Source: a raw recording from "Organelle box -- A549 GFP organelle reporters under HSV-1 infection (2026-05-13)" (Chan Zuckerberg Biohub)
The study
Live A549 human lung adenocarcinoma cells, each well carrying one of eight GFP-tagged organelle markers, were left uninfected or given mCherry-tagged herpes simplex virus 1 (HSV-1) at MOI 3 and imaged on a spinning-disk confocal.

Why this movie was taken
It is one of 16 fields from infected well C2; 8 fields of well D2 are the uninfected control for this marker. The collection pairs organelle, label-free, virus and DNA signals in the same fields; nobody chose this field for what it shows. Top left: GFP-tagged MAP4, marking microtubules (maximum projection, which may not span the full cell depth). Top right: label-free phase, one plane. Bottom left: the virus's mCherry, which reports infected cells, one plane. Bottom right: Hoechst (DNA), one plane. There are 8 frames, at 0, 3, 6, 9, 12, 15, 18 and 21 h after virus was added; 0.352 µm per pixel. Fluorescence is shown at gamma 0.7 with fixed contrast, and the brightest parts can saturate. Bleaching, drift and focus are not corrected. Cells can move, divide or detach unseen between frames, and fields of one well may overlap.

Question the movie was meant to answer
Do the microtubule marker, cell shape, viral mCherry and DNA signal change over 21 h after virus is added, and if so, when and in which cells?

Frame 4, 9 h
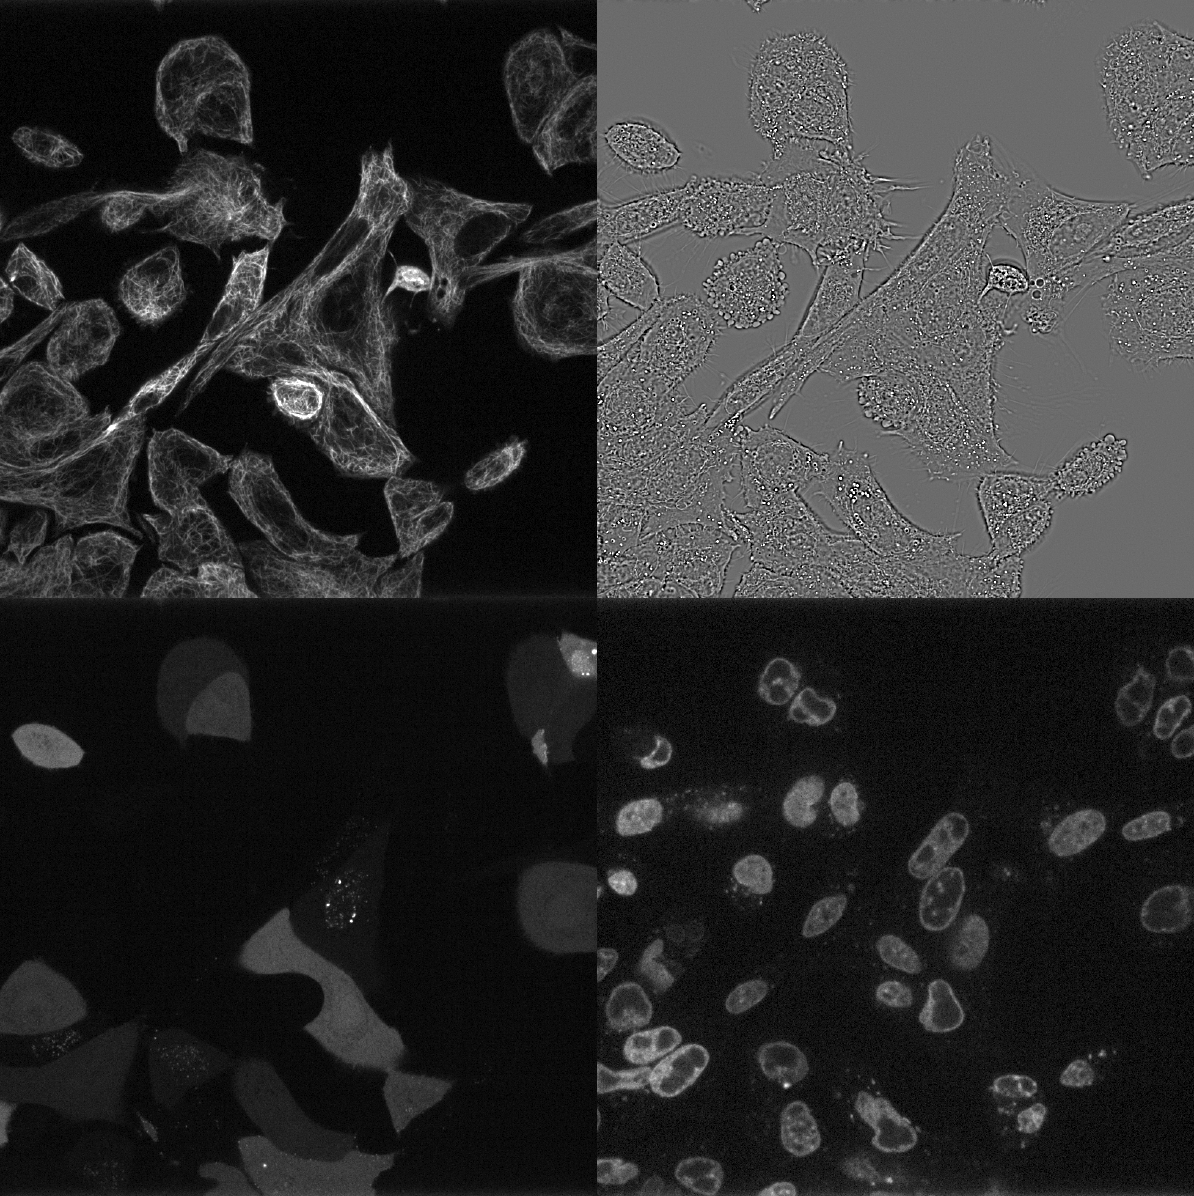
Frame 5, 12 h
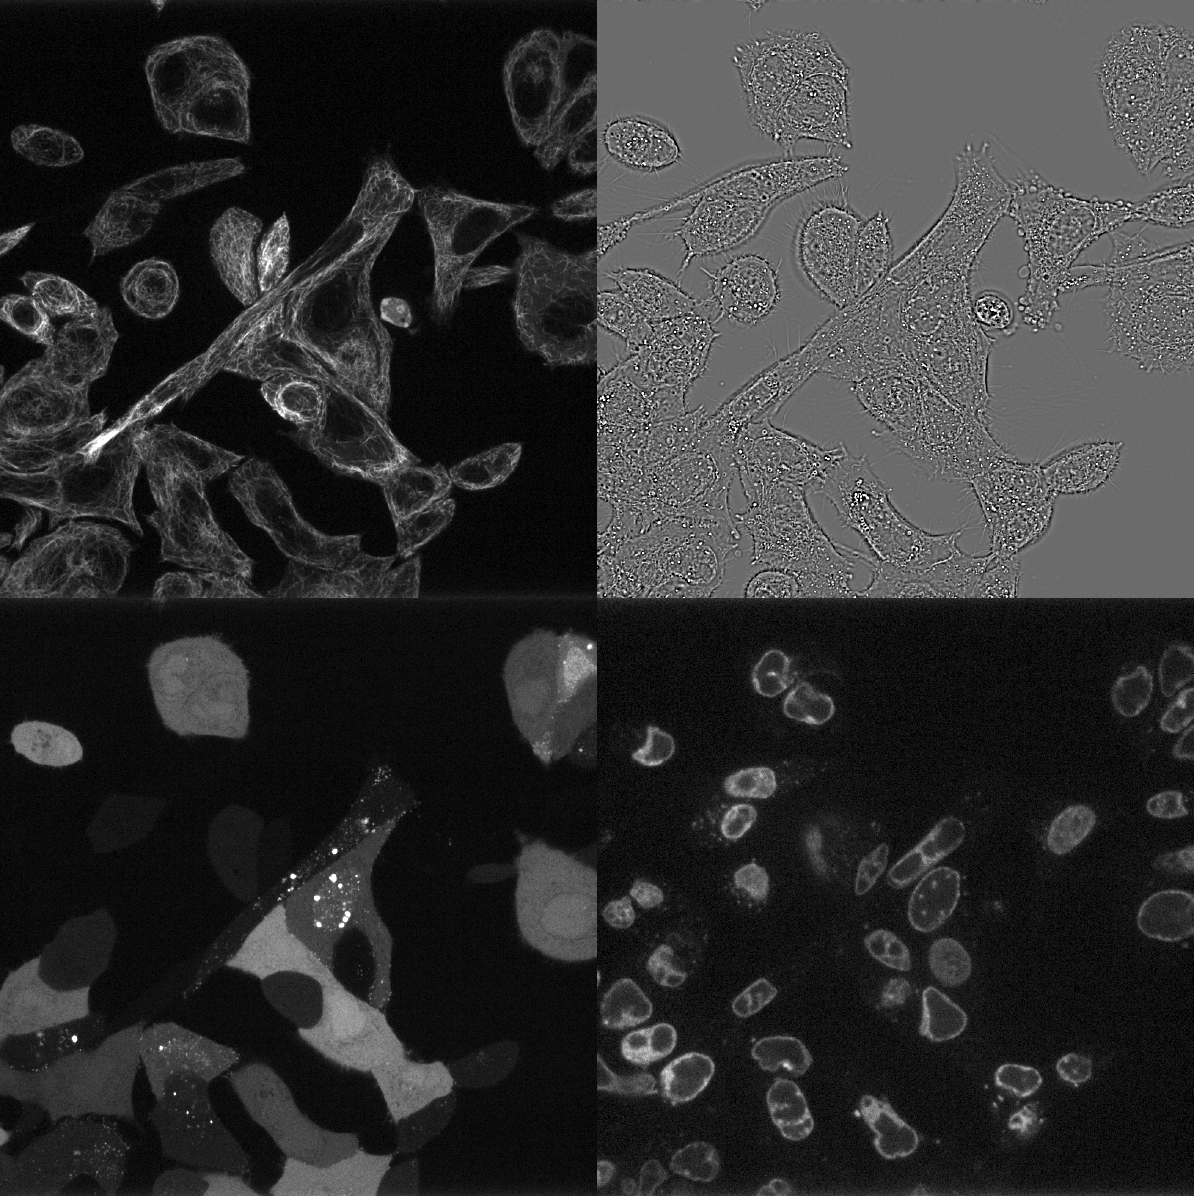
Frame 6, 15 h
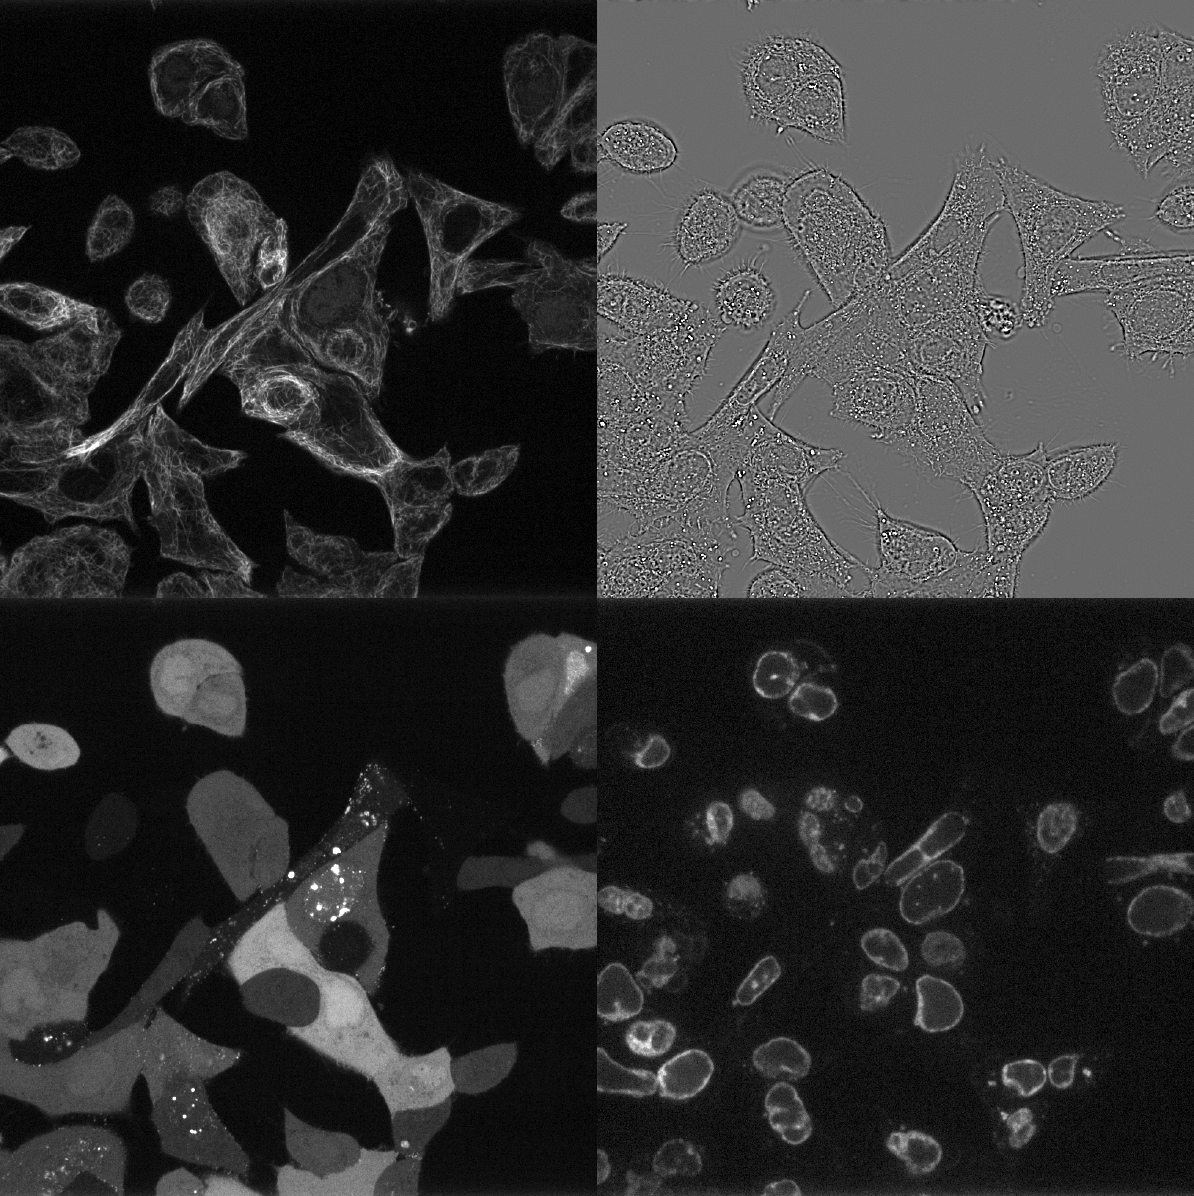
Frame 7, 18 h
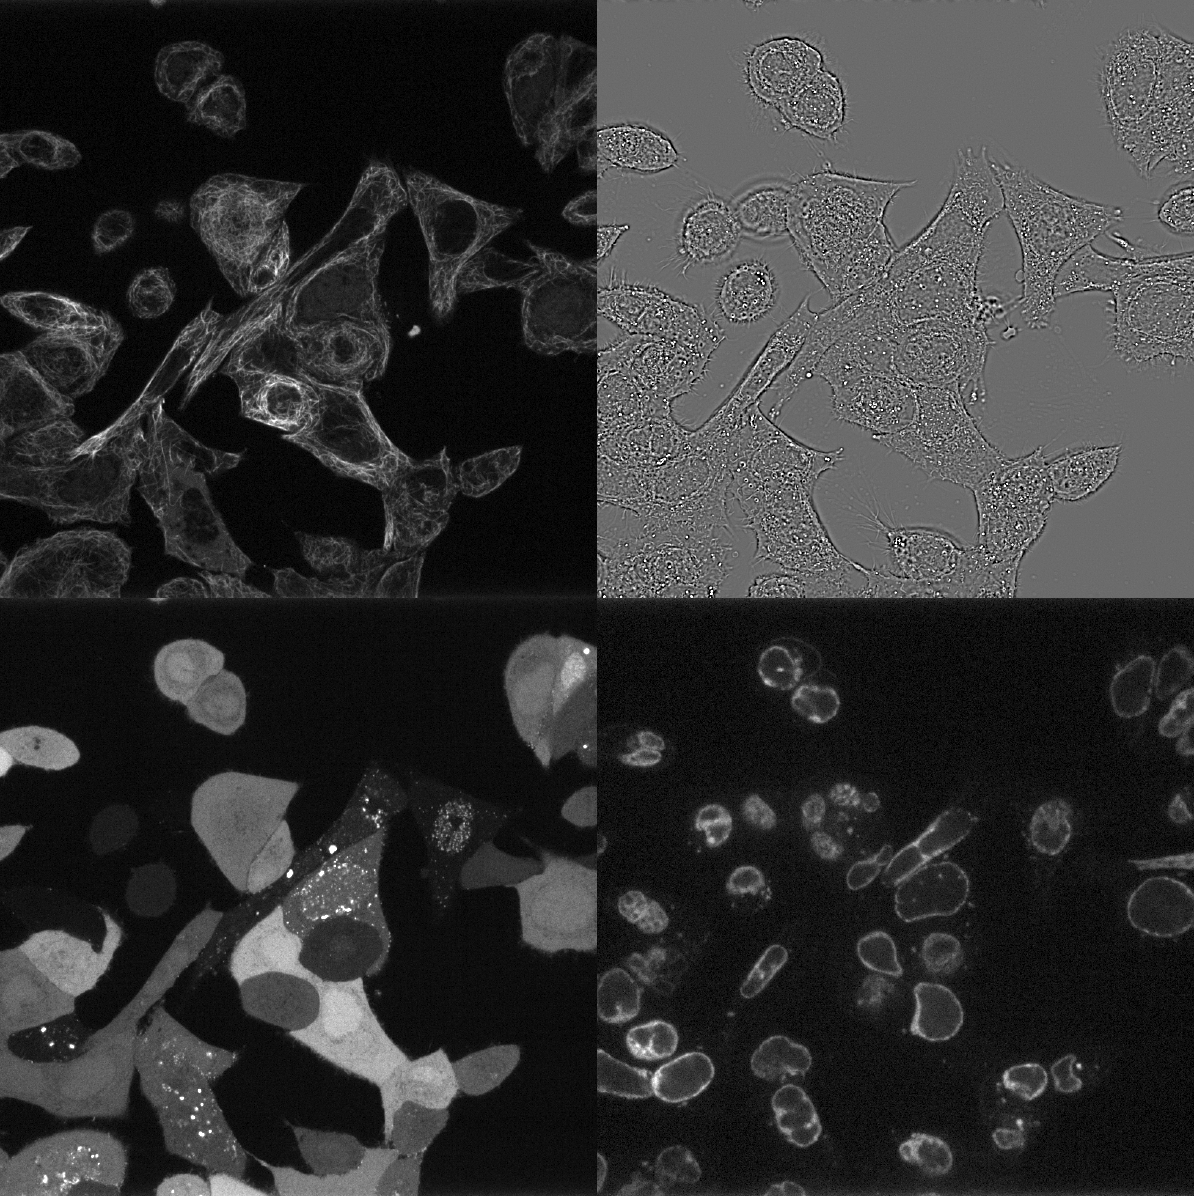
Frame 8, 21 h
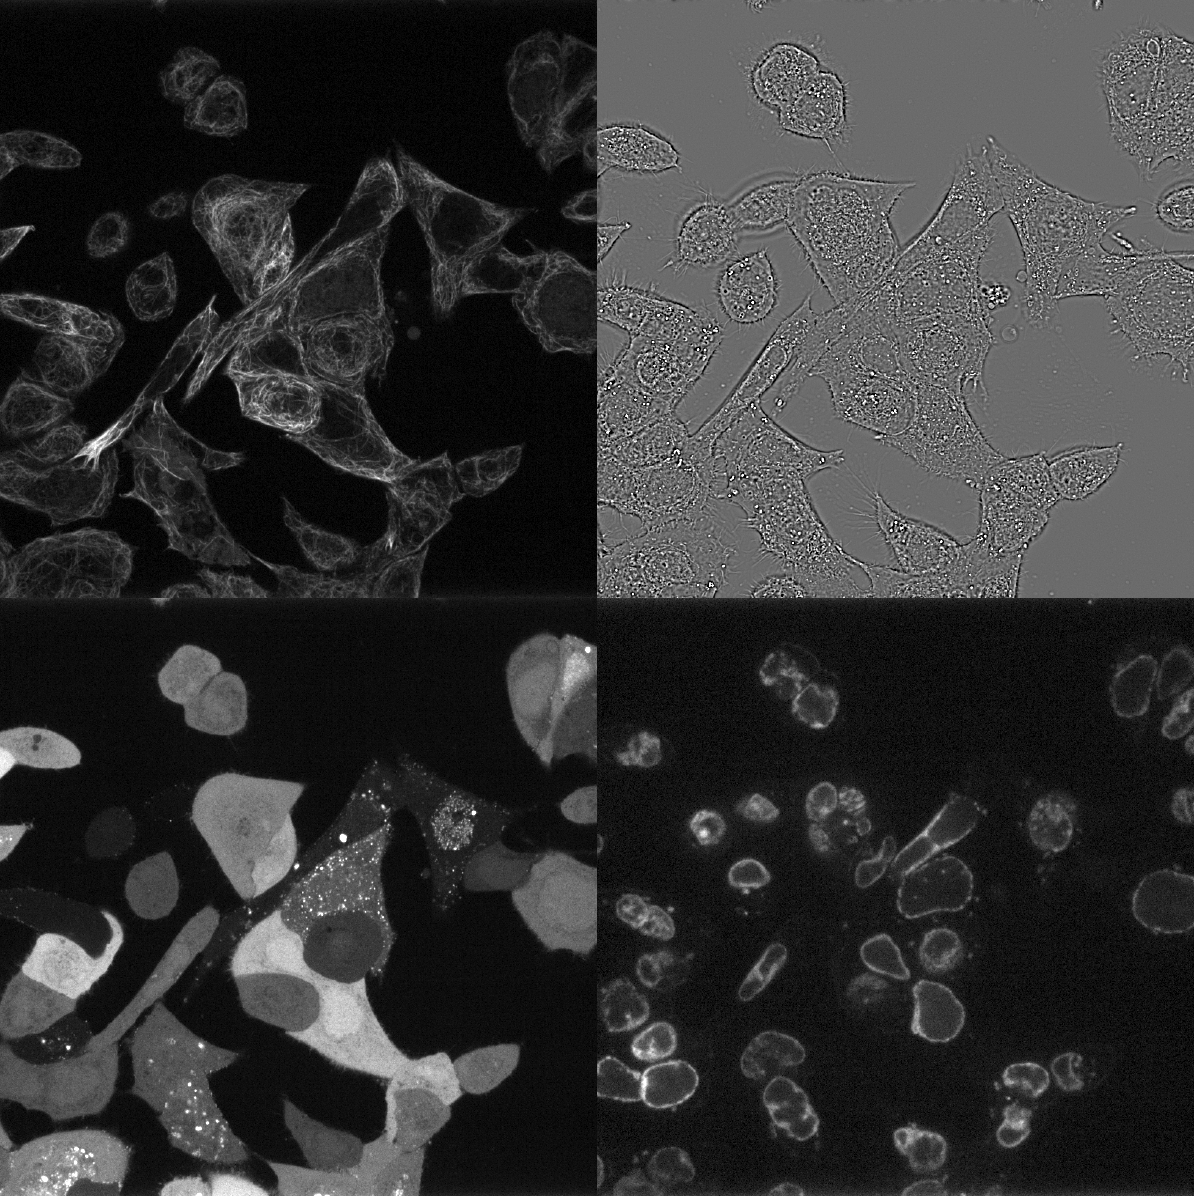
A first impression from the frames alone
A few large nuclear mCherry bodies give way to many small ones inside and outside the nucleus. Seen: a few large, bright nuclear puncta at 12–15 h are replaced by 18 h by many smaller ones along the nuclear edge, inside the nucleus and in the cytoplasm. Established: HSV-1 capsids assemble in the nucleus and exit by envelopment at the nuclear membrane. Inference: large assemblies disperse and part of their content leaves the nucleus. Alternatives are a new cytoplasmic population, a focus shift in this single-plane channel, or tag-driven aggregates dissolving. The tagged protein is not specified.

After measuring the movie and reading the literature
Large viral nuclear bodies shrink in one cell
In one herpes-infected cell the large red bodies seen in the nucleus at 12–15 hours were mostly replaced by small specks by 21 hours, while specks also appeared outside the nucleus; most other cells checked kept their large bodies.

Tests that would settle this could not be run: there is no mCherry z-stack, no frame between three-hourly ones, and no named tag. The claim therefore concerns one nucleus.

Herpes simplex virus builds capsids in the nucleus, and tagged capsid protein can gather there in large bodies. In the cell beside the long spindle, such bodies lie inside the Hoechst rim. Large bodies number 6, 5, 4 and 1 at 12, 15, 18 and 21 h, and the largest shrinks from 89 to 19 pixels between 15 and 21 h. A looser definition gives counts of 6, 6, 5 and 4, with total area still falling from 291 to 79 pixels. Peaks in two cytoplasmic wedges go 0, 7, 17 at 15, 18, 21 h. Small nuclear grains, however, existed from 9 h.

The channel is one optical plane, so bodies moving out of it could imitate the loss. Against that, a body beside the touching spindle cell grows, two Hoechst speckles are followed through 15–21 h, field sharpness does not worsen, and bodies look granular at 18 h. For it, the nucleus changes shape, one speckle dims, and a second spindle body looks smaller at 21 h. I put real break-up at 65%.

Export of the bodies' contents is weaker. Total nuclear signal in the plane is unchanged from 15 to 18 h and falls 8% by 21 h (with saturation). Ordinary egress of pre-existing grains would also explain the cytoplasmic specks.

MAP4-GFP is excluded from this nucleus at 12 h (core/ring 0.27), fills it at 15 h (0.91), then declines to 0.51; the measured spindle nucleus stays dark. Body signal is still maximal at 15 h. GFP is a maximum projection, so overlying material is not excluded. Barrier weakening is a suggestion only.

Repetition counts against generality: 0 clear repeats in three further infected movies. Of 14 other boxes with large bodies, 10 kept or grew them, 3 fell and 1 fluctuated; two of the falls come with cell contraction or movement, and in the third the largest body grew. Neither uninfected movie has bodies.

The record names no tag and has no paper. The nearest paper opened, PMC3432071, describes VP26-tag aggregates accumulating as dead-end products. PMC8673650 images VP26-mCherry with Hoechst to 12 h, and PMC6584977 shows pore dilation by electron microscopy. What remains is apparent loss of such bodies in one followed cell; two live-imaging papers could not be opened and may already show it. Fast mCherry z-stacks over 12–21 h would decide.

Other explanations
1) Bodies left the single mCherry plane as the nucleus changed shape, about 30%. For: one optical section; nucleus widened; one Hoechst speckle dimmed 91 to 42 to 58; fewer speckles after 12 h; a second spindle body looks smaller at 21 h. Against: whole-field sharpness not worse (mCherry edge .144, .145, .158, .162; Hoechst .106, .114, .115, .113), two speckles retained, granular intermediate, nearby body grows. 2) Cytoplasmic puncta are a separate population, from ordinary egress of small nuclear puncta: about 60%, compatible with break-up. For: small puncta existed from 9 h, no net nuclear loss at 15–18 h, cytoplasmic puncta in other cells that keep bodies. Against: none seen in the wedges until bodies shrink. 3) Puncta overlie or arrive from the spindle cell, about 10%, mainly at the upper left. 4) Tag-driven aggregates dissolving: a version of the main explanation, not separable without the tag's identity. 5) GFP fill comes from the maximum projection or an overlying cell, about 30%. Against: smooth and nucleus-shaped. Bleaching or display scaling would not shrink bodies beside a growing one.

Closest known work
Nearest opened: PMC3432071. Tagged VP26 forms nuclear aggregates that increase over 4–12 h, usually lack capsids and are called dead-end products. Same: large nuclear bodies and grainy nuclei. Left as new: apparent loss of such bodies in one followed cell. PMC8673650 (opened): VP26-mCherry and Hoechst at 4, 8, 12 h; capsids enter chromatin more easily late; no body break-up in passages read. PMC6584977 (opened): EM of dilated pores releasing capsids in fixed cells; no aggregates in passages read. PMC6832731 (opened by keyword): not informative on this. PMC2346754 and PMC2395178, live imaging studies, could not be opened and may already show it.

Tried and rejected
Ray-traced outline merged with the neighbour's rim. Cytoplasmic counts in a check are invalid and were redone. A check printed nothing and was rerun; a check crashed and was rerun. The automatic screen for GFP-filled nuclei missed the known target, so its hits and negatives carry no weight. General loss of large bodies with time is rejected: the main field rises from 15 at 12 h to 42 at 21 h. By eye, a nucleus in C_2_4 at 21 h is GFP-filled without large bodies, and a lower main-field cell has diffuse cytoplasmic GFP, a dark nucleus and kept bodies.

